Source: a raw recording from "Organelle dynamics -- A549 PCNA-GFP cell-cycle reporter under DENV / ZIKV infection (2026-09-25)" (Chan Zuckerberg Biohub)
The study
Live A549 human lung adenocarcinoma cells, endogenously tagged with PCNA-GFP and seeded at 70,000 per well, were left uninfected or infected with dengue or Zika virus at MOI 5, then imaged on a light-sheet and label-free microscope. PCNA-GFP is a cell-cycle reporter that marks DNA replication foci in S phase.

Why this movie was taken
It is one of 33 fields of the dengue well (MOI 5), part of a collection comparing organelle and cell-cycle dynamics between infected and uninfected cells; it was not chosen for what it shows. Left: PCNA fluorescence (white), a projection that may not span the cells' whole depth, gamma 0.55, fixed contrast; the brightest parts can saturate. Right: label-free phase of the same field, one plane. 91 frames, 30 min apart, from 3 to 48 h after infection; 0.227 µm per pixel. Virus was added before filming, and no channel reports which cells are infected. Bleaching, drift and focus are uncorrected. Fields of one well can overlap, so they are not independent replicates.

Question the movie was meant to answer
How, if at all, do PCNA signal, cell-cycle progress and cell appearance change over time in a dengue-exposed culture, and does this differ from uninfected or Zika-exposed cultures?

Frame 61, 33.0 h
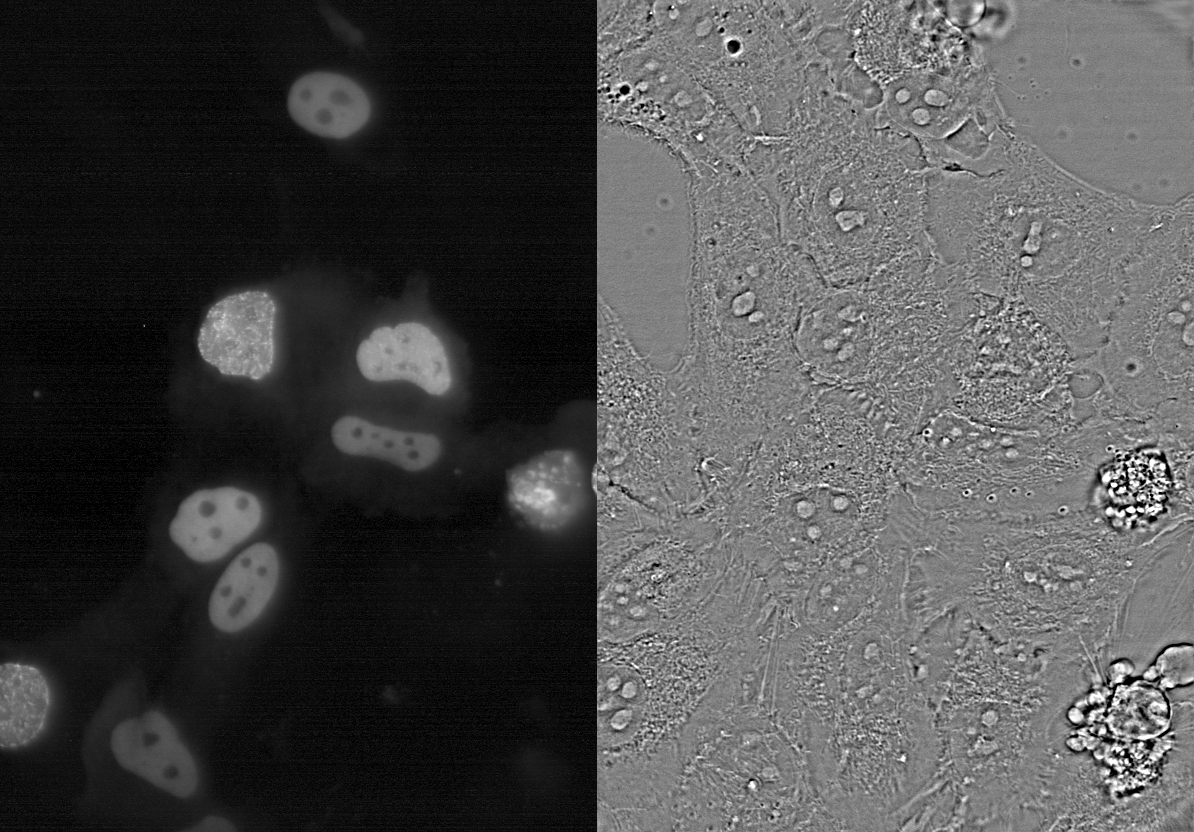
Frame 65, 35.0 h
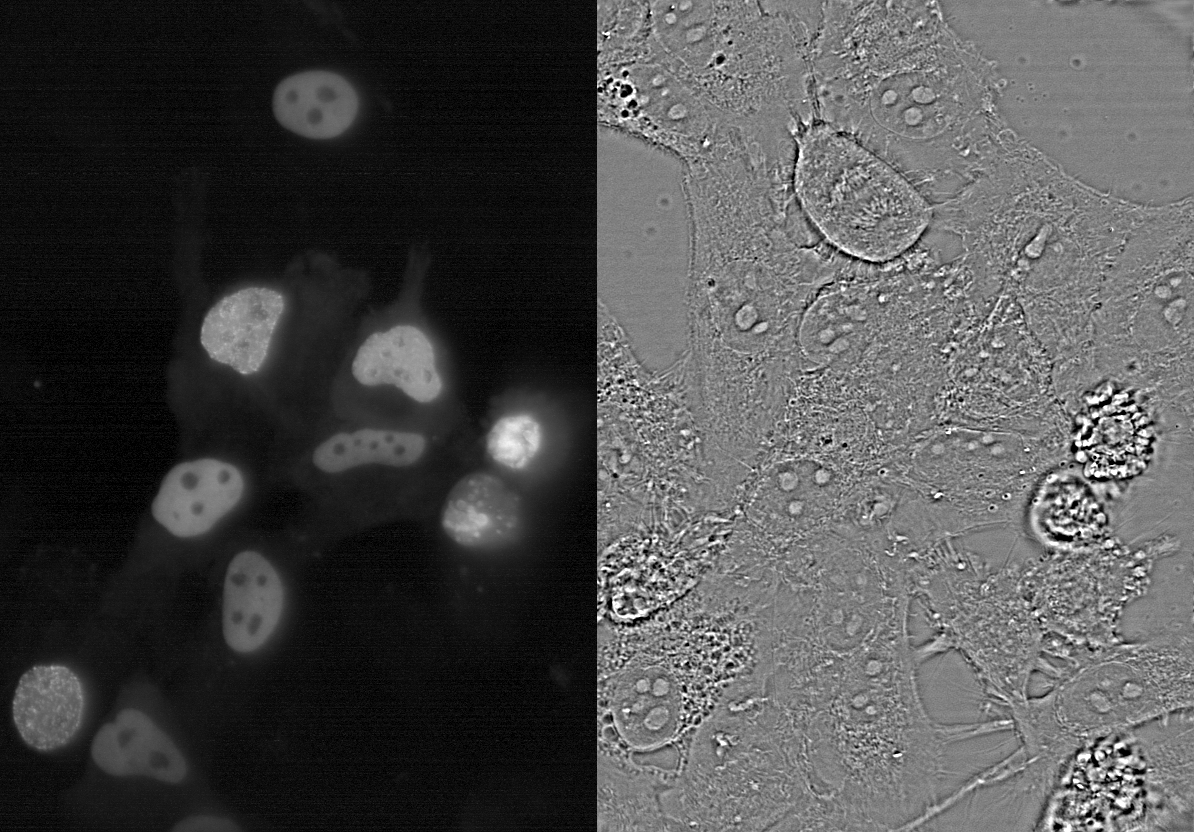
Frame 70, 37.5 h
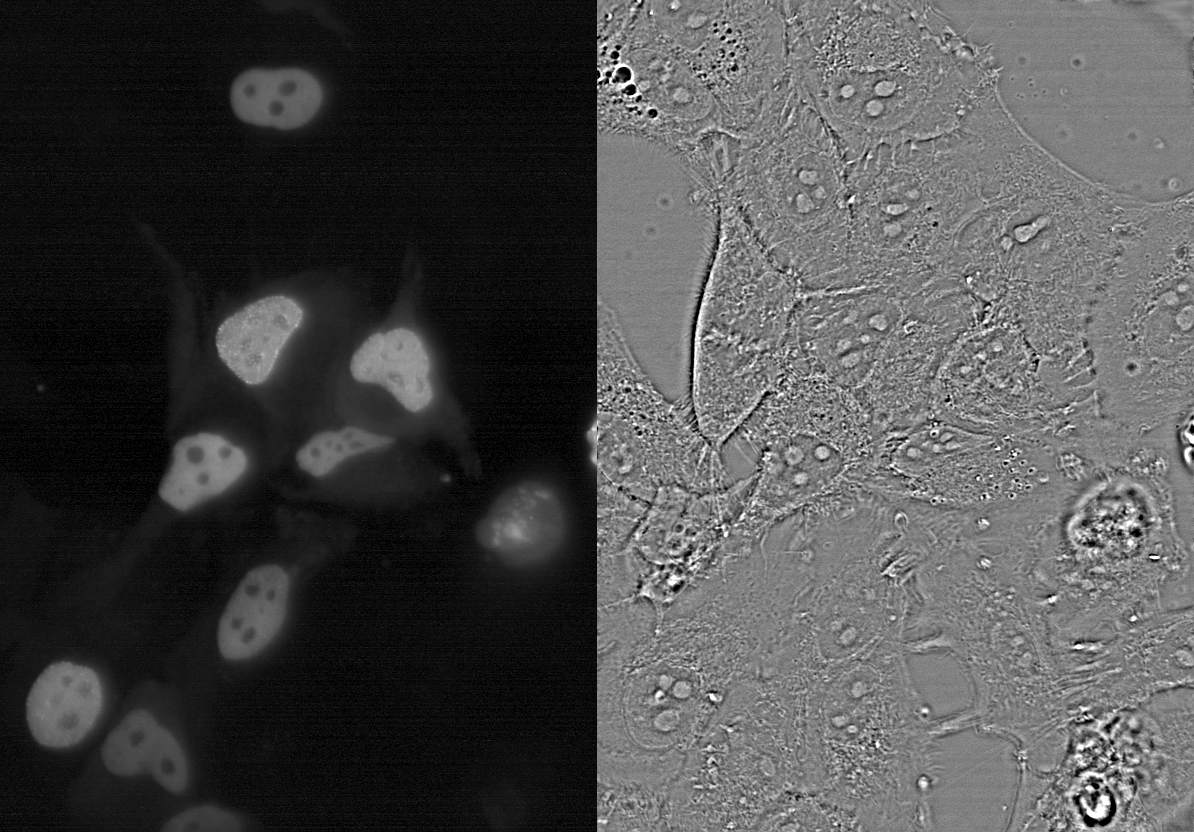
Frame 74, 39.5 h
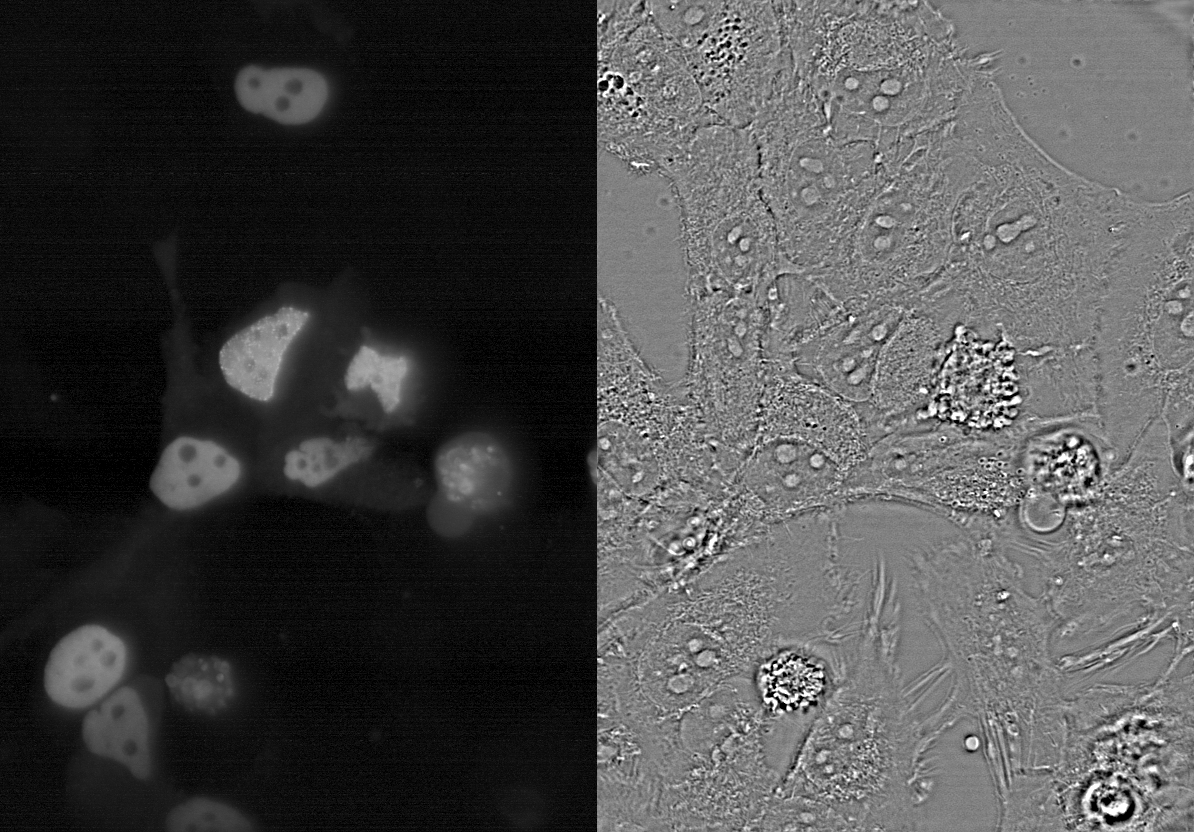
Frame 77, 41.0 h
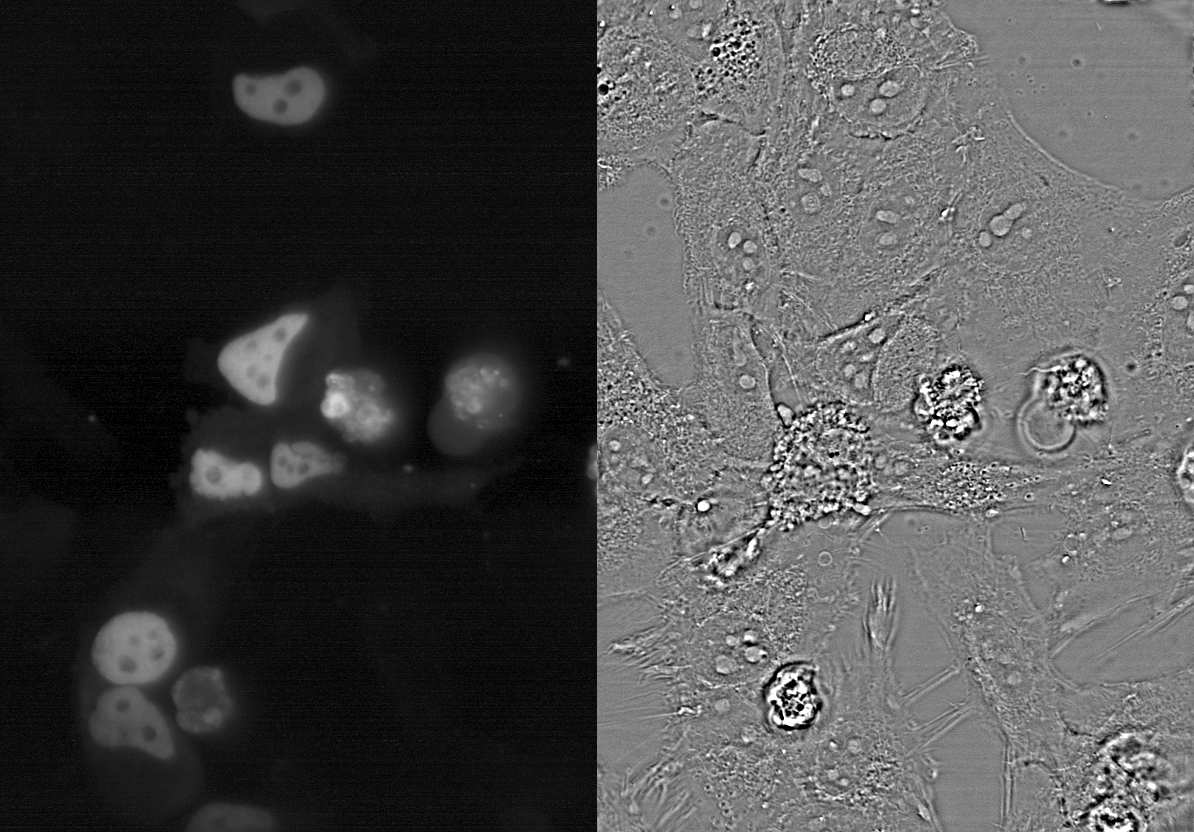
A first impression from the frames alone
PCNA foci refill an undivided nucleus about 7 h after its late-S pattern ended. Seen: this nucleus replicated from about 12.5 h, showed coarse late-S clusters at 24.0-24.5 h and became smooth by 26 h. It then filled with fine foci and a marked rim between 32.5 and 33.0 h with no intervening mitosis. The foci faded by 40.5 h without a coarse late pattern, and the cell died at 42.0 h. Earlier notes record unchanged total PCNA, so the clamp was redistributed. Inference: partial re-replication or prolonged repair loading in a G2-stalled cell. The return of rim labelling looks more like a replication pattern than scattered damage spots. In a cell with suppressed CDK1 activity, relicensing is a real possibility. This is one cell and its infection status is unknown.

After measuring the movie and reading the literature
DNA-copying spots vanish and return mid-S phase
In six of about 22 tracked nuclei copying their DNA in one dengue-exposed well, and in none of 15 uninfected tracks, the bright copying spots dimmed or vanished for half an hour to about eight hours and came back without a division, which looks more like an interrupted round of copying than a second one, though DNA synthesis and infection were not measured.

What was not tested comes first: there is no EdU, DNA content, infection marker or z-stack, so DNA synthesis, the dengue link and mechanism are inferred.

The nucleus does refill with PCNA foci at 33 h without dividing. Tracking is unbroken, texture rises from 0.063 to 0.108 in two frames, and neighbours do not change. The story around it needs correcting. The same nucleus had already gone smooth at 21.0-22.0 h, regained foci at 22.5 h, dimmed at 23.0 h and refilled by 24.5 h. Its sister stayed focal during the first smooth interval and lost its own foci in the frame in which the target's returned. The 24.5 h pattern was not a finished late S: contrast reached 0.42, against 0.57-0.92 at 8 of 8 detected uninfected exits.

The most economical reading is one S phase that is interrupted. The best parallel is a single nucleus in dengue field 0384, which lost its foci at 17.5-19.0 h, regained them, reached unmistakable late S and divided. Foci loss and return therefore need not mean a second S phase. Interruptions occurred in 6 of about 22 dengue tracks, 4 of them clear, against 0 of 15 uninfected tracks. All began at 15 h or later.

Several results limit this. The cut-off was chosen after seeing the data; with only the 4 clear cases the contrast is not significant (about 0.11, against 0.03 for 6). Some uninfected tracks are the same binucleate cell, with a tracking gap. There is one well per condition. The target's 7.5 h gap is longer than any other pause, and its second episode was weak, did not reach late S and ended in death, so repair loading remains possible. Total PCNA and area did not rise, but bleaching is uncorrected.

Could the projection have made it? It may miss depth, and blur of 2 px nearly reproduces the edge sharpness of one smooth frame. Nucleolar contrast disagrees with blur for that pair but is inconclusive or opposite in others. The opposite behaviour of the sister in the same frame is the stronger argument against an optical cause.

The nearest paper opened, PMC11765805, shows that hydroxyurea strips PCNA from forks within minutes and that foci return on washout, followed by division. The integrated stress response slows forks within an hour (PMC7366693), and dengue activates it in A549 cells after 12 h, peaking at 24 h (PMC10653888). That chain fits the timing and is untested here. What is left as new is spontaneous, asynchronous mid-S loss and return of PCNA in a dengue-exposed well. The record has no paper, and I found no report of it.

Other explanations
1. Repair or stress loading of PCNA in a stalled, dying cell (about 0.2). For: second episode weaker (p98 0.20-0.30), about 7 h, no late pattern, then death. Against: abrupt nucleus-wide onset with rim labelling; earlier flickers lay inside S. It may account for the phase after 34 h.
2. Partial re-replication or relicensing after a finished S (about 0.1). For: foci and rim return with no mitosis; no DNA measurement excludes it. Against: no late-S pattern before the gap, earlier off/on cycles, no rise in PCNA total or area; in 0384 nucleus 9 the same sequence ended in normal late S and division.
3. Local defocus or limited projection depth (about 0.05). For: smooth frames lose both rim and foci; edge sharpness alone is nearly reproduced by blur for frames 62/58, and the hole measure is inconsistent across pairs. Against: sister changes oppositely in the same frame; smooth intervals last up to 8 h with visible nucleoli.
4. Cell swap or missed division (below 0.02): unbroken 30-min track.
5. For the dengue link: well-level differences (medium, light, density, general dying) with no role for virus. Pauses are asynchronous between neighbours, but with one well per condition this cannot be excluded.

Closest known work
Nearest: PMC11765805 (passages opened): live PCNA/RPA1 imaging in HeLa, PC3 and DU145. Same: hydroxyurea removes PCNA foci within minutes; after washout foci return and cells finish S and divide. Differs: drug-imposed single pause, no virus. Left as new: spontaneous, asynchronous, sometimes repeated loss and return of PCNA foci in mid-S in a dengue-exposed culture.
PMC7366693 (passages opened): integrated stress response cuts DNA synthesis and fork progression within 1 h, reversibly; the authors suggest relevance to virus defence. Differs: drug triggers, fixed EdU and fibre assays, no dengue.
PMC10653888 (passages opened): in A549, dengue 4 and Zika induce PKR-dependent eIF2-alpha phosphorylation after 12 h, peaking at 24 h; only dengue arrests translation. Differs: no host DNA replication in the passages read; our serotype is unknown.
PMC9093132 (passages opened): Zika causes DNA damage and unscheduled mitosis in neural progenitors without ATR/ATM/Chk1 activation. Differs: other virus and cells, no live PCNA in the passages read.
Abstracts only: PMC6914801 (ATAD5 unloads PCNA at stalled forks); PMC3447815 and PMC5464964 (live PCNA staging); PMC10338338 (cell-cycle reversal after CDK4/6 loss).

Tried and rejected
Second S phase after a completed first (no terminal late-S pattern, no rise in PCNA or area). Global focus or bleaching (neighbours unchanged, sister opposite). Local blur: disfavoured, simulation mixed. Field overlap: phase correlation between dengue fields gave 5.1-6.6 SD with the higher peaks at zero shift, versus 10 SD for a shifted positive control, so no large overlap found; small overlap not excluded. Automated hits that were not pauses: sister at frames 76-80 and Zika nucleus 6 at frame 66 (dying nuclei; the Zika one); 0139 tracks 35, 36 and 69 and main 31, judged dead bodies from position, brightness and the field views; minimum at frame 18 of 0384 nucleus 2 (mitosis). Zika cannot serve as contrast.

